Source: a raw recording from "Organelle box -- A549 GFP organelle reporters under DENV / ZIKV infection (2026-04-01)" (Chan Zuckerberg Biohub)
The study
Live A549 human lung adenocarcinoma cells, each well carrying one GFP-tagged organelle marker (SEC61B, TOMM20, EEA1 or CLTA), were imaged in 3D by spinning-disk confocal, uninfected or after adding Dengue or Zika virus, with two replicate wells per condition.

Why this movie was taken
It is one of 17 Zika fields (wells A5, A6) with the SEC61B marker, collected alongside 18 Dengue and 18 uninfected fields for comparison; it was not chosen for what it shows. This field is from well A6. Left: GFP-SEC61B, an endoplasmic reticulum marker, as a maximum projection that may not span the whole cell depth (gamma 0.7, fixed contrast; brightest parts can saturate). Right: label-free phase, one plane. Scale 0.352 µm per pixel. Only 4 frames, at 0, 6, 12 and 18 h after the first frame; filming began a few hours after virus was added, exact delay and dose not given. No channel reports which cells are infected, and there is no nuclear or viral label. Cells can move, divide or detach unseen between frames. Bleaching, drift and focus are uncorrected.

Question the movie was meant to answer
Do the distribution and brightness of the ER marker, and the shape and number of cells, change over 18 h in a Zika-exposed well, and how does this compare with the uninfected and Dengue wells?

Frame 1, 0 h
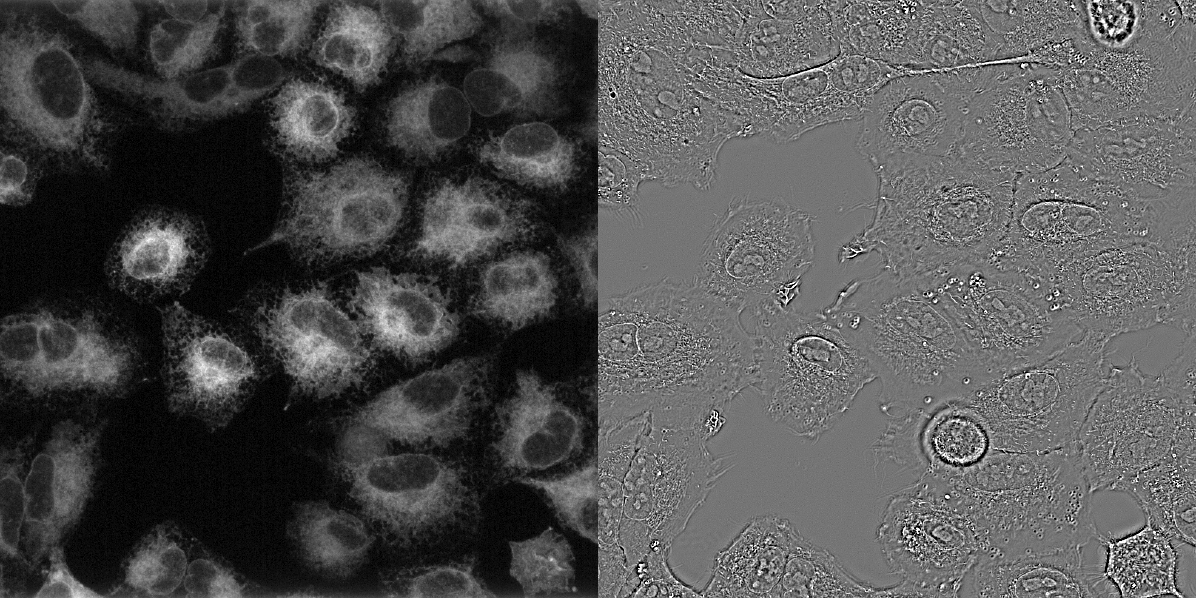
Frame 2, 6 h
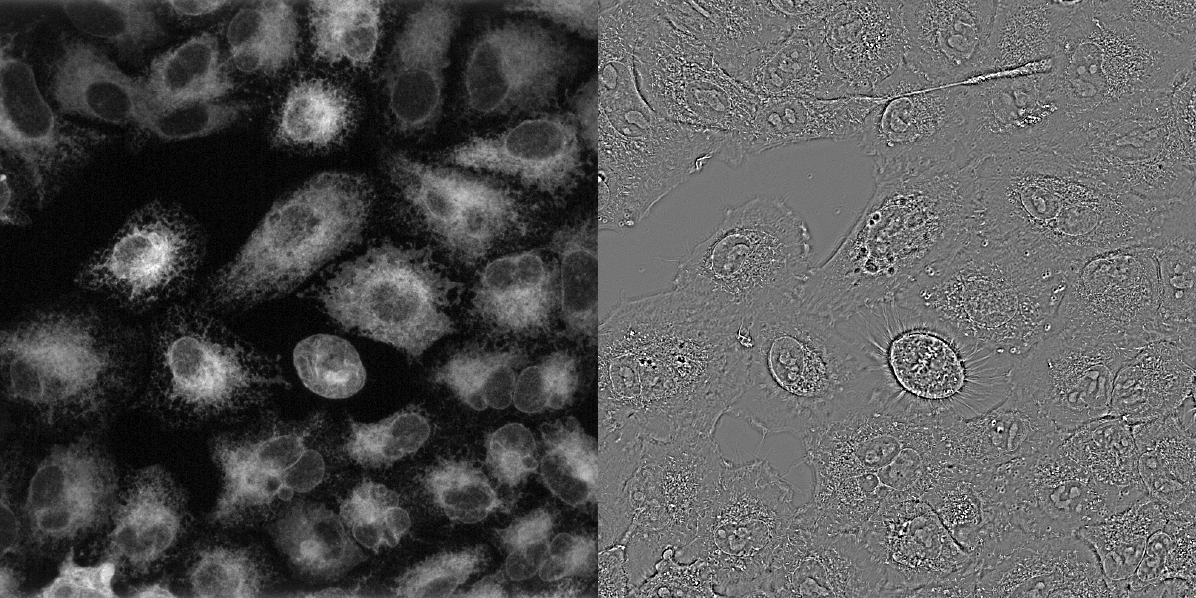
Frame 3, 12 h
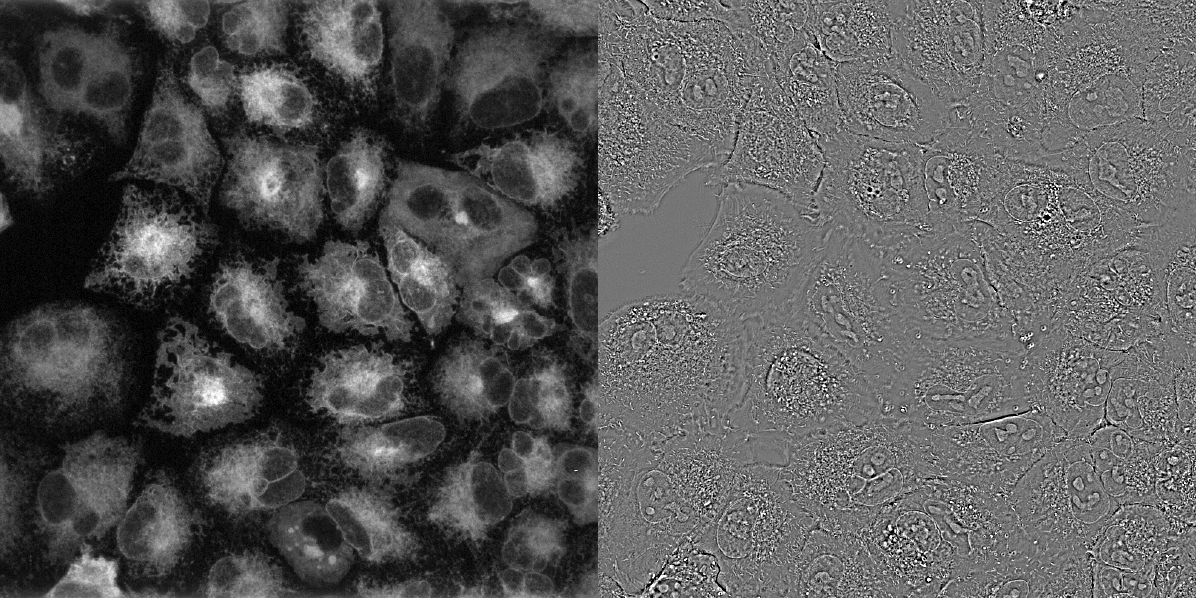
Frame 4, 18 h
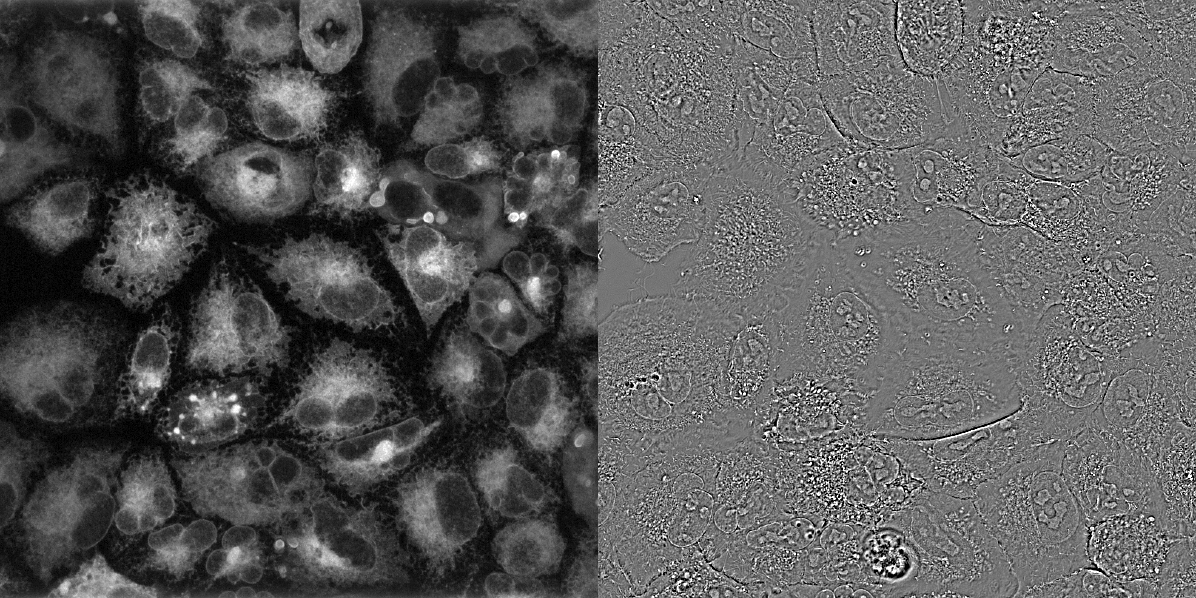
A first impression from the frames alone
Possible single-cell sequence from inclusions to a ring-shaped ER focus to an ER mass beside a SEC61B-free void. Seen: cells in nearly the same place show round perinuclear inclusions in phase at 6 h, a small ring-shaped SEC61B focus with an unclear nuclear outline at 12 h, and at 18 h a bright mass against a sharp-edged, eye-shaped void darker than neighbouring nuclei. The notes mention the inclusions and ring separately, and do not discuss the void. Known: in a maximum projection, ER above and below a nucleus usually keeps it grey, so a darker area means little ER through the projected depth. Inference: the void may be a large vacuole, a nucleus squeezed by the ER mass, or condensed chromosomes. If these frames show one cell, they could be stages of building a centrosome-centred compartment that then deforms the cell interior. Division or replacement between frames is not excluded.

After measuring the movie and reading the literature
Dark void may be a dented nucleus
In 1 cell of a Zika-exposed well, the hole in an ER ring coincides with a dark-in-phase inclusion, and a black void seen 6 hours later may be an uncovered part of the nucleus, although no DNA label could test this.

The missing tests come first: this movie has no DNA, centrosome, lipid or viral label, no z-slices and only four time points, so the nature of the void and of the inclusions, and infection itself, cannot be settled. Everything below concerns 1 cell.

The reader saw inclusions at 6 h, an ER ring at 12 h and an ER mass beside a dark void at 18 h. All three images are real and essentially unsaturated.

The ring hole coincides with a phase-dark inclusion in 2 of 2 frames that show a focus, within about 1 µm; such phase minima lie near 0.25% and 0.4% of bright cytoplasm. I therefore think the hole is probably the inclusion. Against this, inclusions do not generally exclude the marker: 17 of 67 strong ones over six movies show a clear dip, only 1 of 13 in this movie, and most of the 17 are in an uninfected field. Nor is an inclusion-cored focus a Zika feature: 1 of 215 foci in Zika fields, 1 of 92 in Dengue and 3 of 85 in uninfected ones.

The void is the most contrasted enclosed dark area my detector found, but it is not exceptionally empty: its grey level, 36, lies within the 27 to 58 of nuclear regions in the same frame. One phase-bright body lies inside it and a second just outside. The inside body exceeds all 35 cytoplasmic granules in brightness, and no other placement in the cell matches it; but it is smaller and brighter than two measured nucleoli. A partly covered, perhaps indented nucleus is my leading reading at about 60%; a vacuole remains at about 25%.

Projection could have produced part of this: phase is one plane, GFP a maximum projection, so an inclusion at another depth could sit over the ring, and overlapping ER could turn a normal nucleus into an eye-shaped void.

The 12 to 18 h link is good; the 6 to 12 h link is not proven, since a small new neighbour appears.

The whole sequence was found in 0 of 5 other movies. No paper accompanies the data. The nearest opened paper, PMC8699624, already shows a ring-shaped ER compartment round the centrosome beside a bean-shaped nucleus; PMC10754076 shows ER clusters converging live, and PMC13517270 strain dependence. What is left as new is one inclusion at one ring hole. The practical lesson is a caution: a ring in an ER projection need not have a centrosome as its core.

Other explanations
1) Centrosome-centred toroidal viroplasm as published for ZIKV MR766 (about 20% as the cause of the hole). For: ring and bent nucleus in print; inclusions rarely make GFP holes here (17 of 67). Against: a strong inclusion at the hole in 2 of 2 frames. Both may coexist at one site. Untested: no centrosome label.
2) Void is a vacuole, or a vacuole holding a granule (about 25%). For: sharp edge, contrast, a body smaller and brighter than neighbouring nucleoli (1.95 against about 3.05 µm). Against: no clear vacuole outline in phase; grey within the nuclear range; no other clear nucleus in the cell.
3) Condensed chromosomes (about 7%). For: a rounded cell at (331,30) has a similar void (42). Against: the cell is spread, with a one-sided ER mass and a compact body in the void.
4) Division or replacement between 6 and 12 h (about 25%, independent of 1-3). For: new neighbour, 18 µm shift. Against: 84% of area kept, inclusions kept, a rounded cell nearby at 6 h can supply newcomers.
5) Projection effect: could create an apparent ring round an inclusion at another depth, or a crescent void where ER overlaps a nucleus of normal shape (about 20%); not excluded. Saturation or panel shift: under 3%.

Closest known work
Nearest: PMC8699624 (opened). ZIKV in SNB19 astrocytoma cells gathers ER into a toroidal viroplasm beside the nucleus, centrosome in the core, nucleus typically concave 'bean-like'; 60% toroidal, 19% spherical at 24 h. Same: ER mass, ring, bent nucleus. Differs: infection and centrosome labelled, other cell line. Its text suggests Fig. 1a-e and Movie S1 show this; not viewed. Left as new: only a phase-dark inclusion at the ring hole, in 1 cell.
PMC13517270 (opened): same group; of three viruses only MR766 consistently forms the toroid; strain here unknown.
PMC10754076 (opened): live imaging, ZIKV ER clusters grow, merge and converge into perinuclear masses of 50-300 µm²; no inclusion-cored ring in the passages read.
PMC9640912 (opened): live reporter, Dengue raises perinuclear ER signal.
PMC2760139, PMC7662613 (abstracts in a check only, not opened): flaviviruses and lipid droplets.

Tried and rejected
General rule 'inclusions exclude the ER marker': 17 of 67, not supported as a rule. Inclusion-cored ER foci as a Zika feature: 1 of 215, rejected. My earlier statement that two nucleolus-like bodies lie in the void: wrong, one does. Void detector over six movies: no repeat of the combination. Ring detectors: non-specific, uninfected fields score like Zika. Phase-dark spot counts at the weak threshold are dominated by texture. Watershed areas unreliable outside the target.

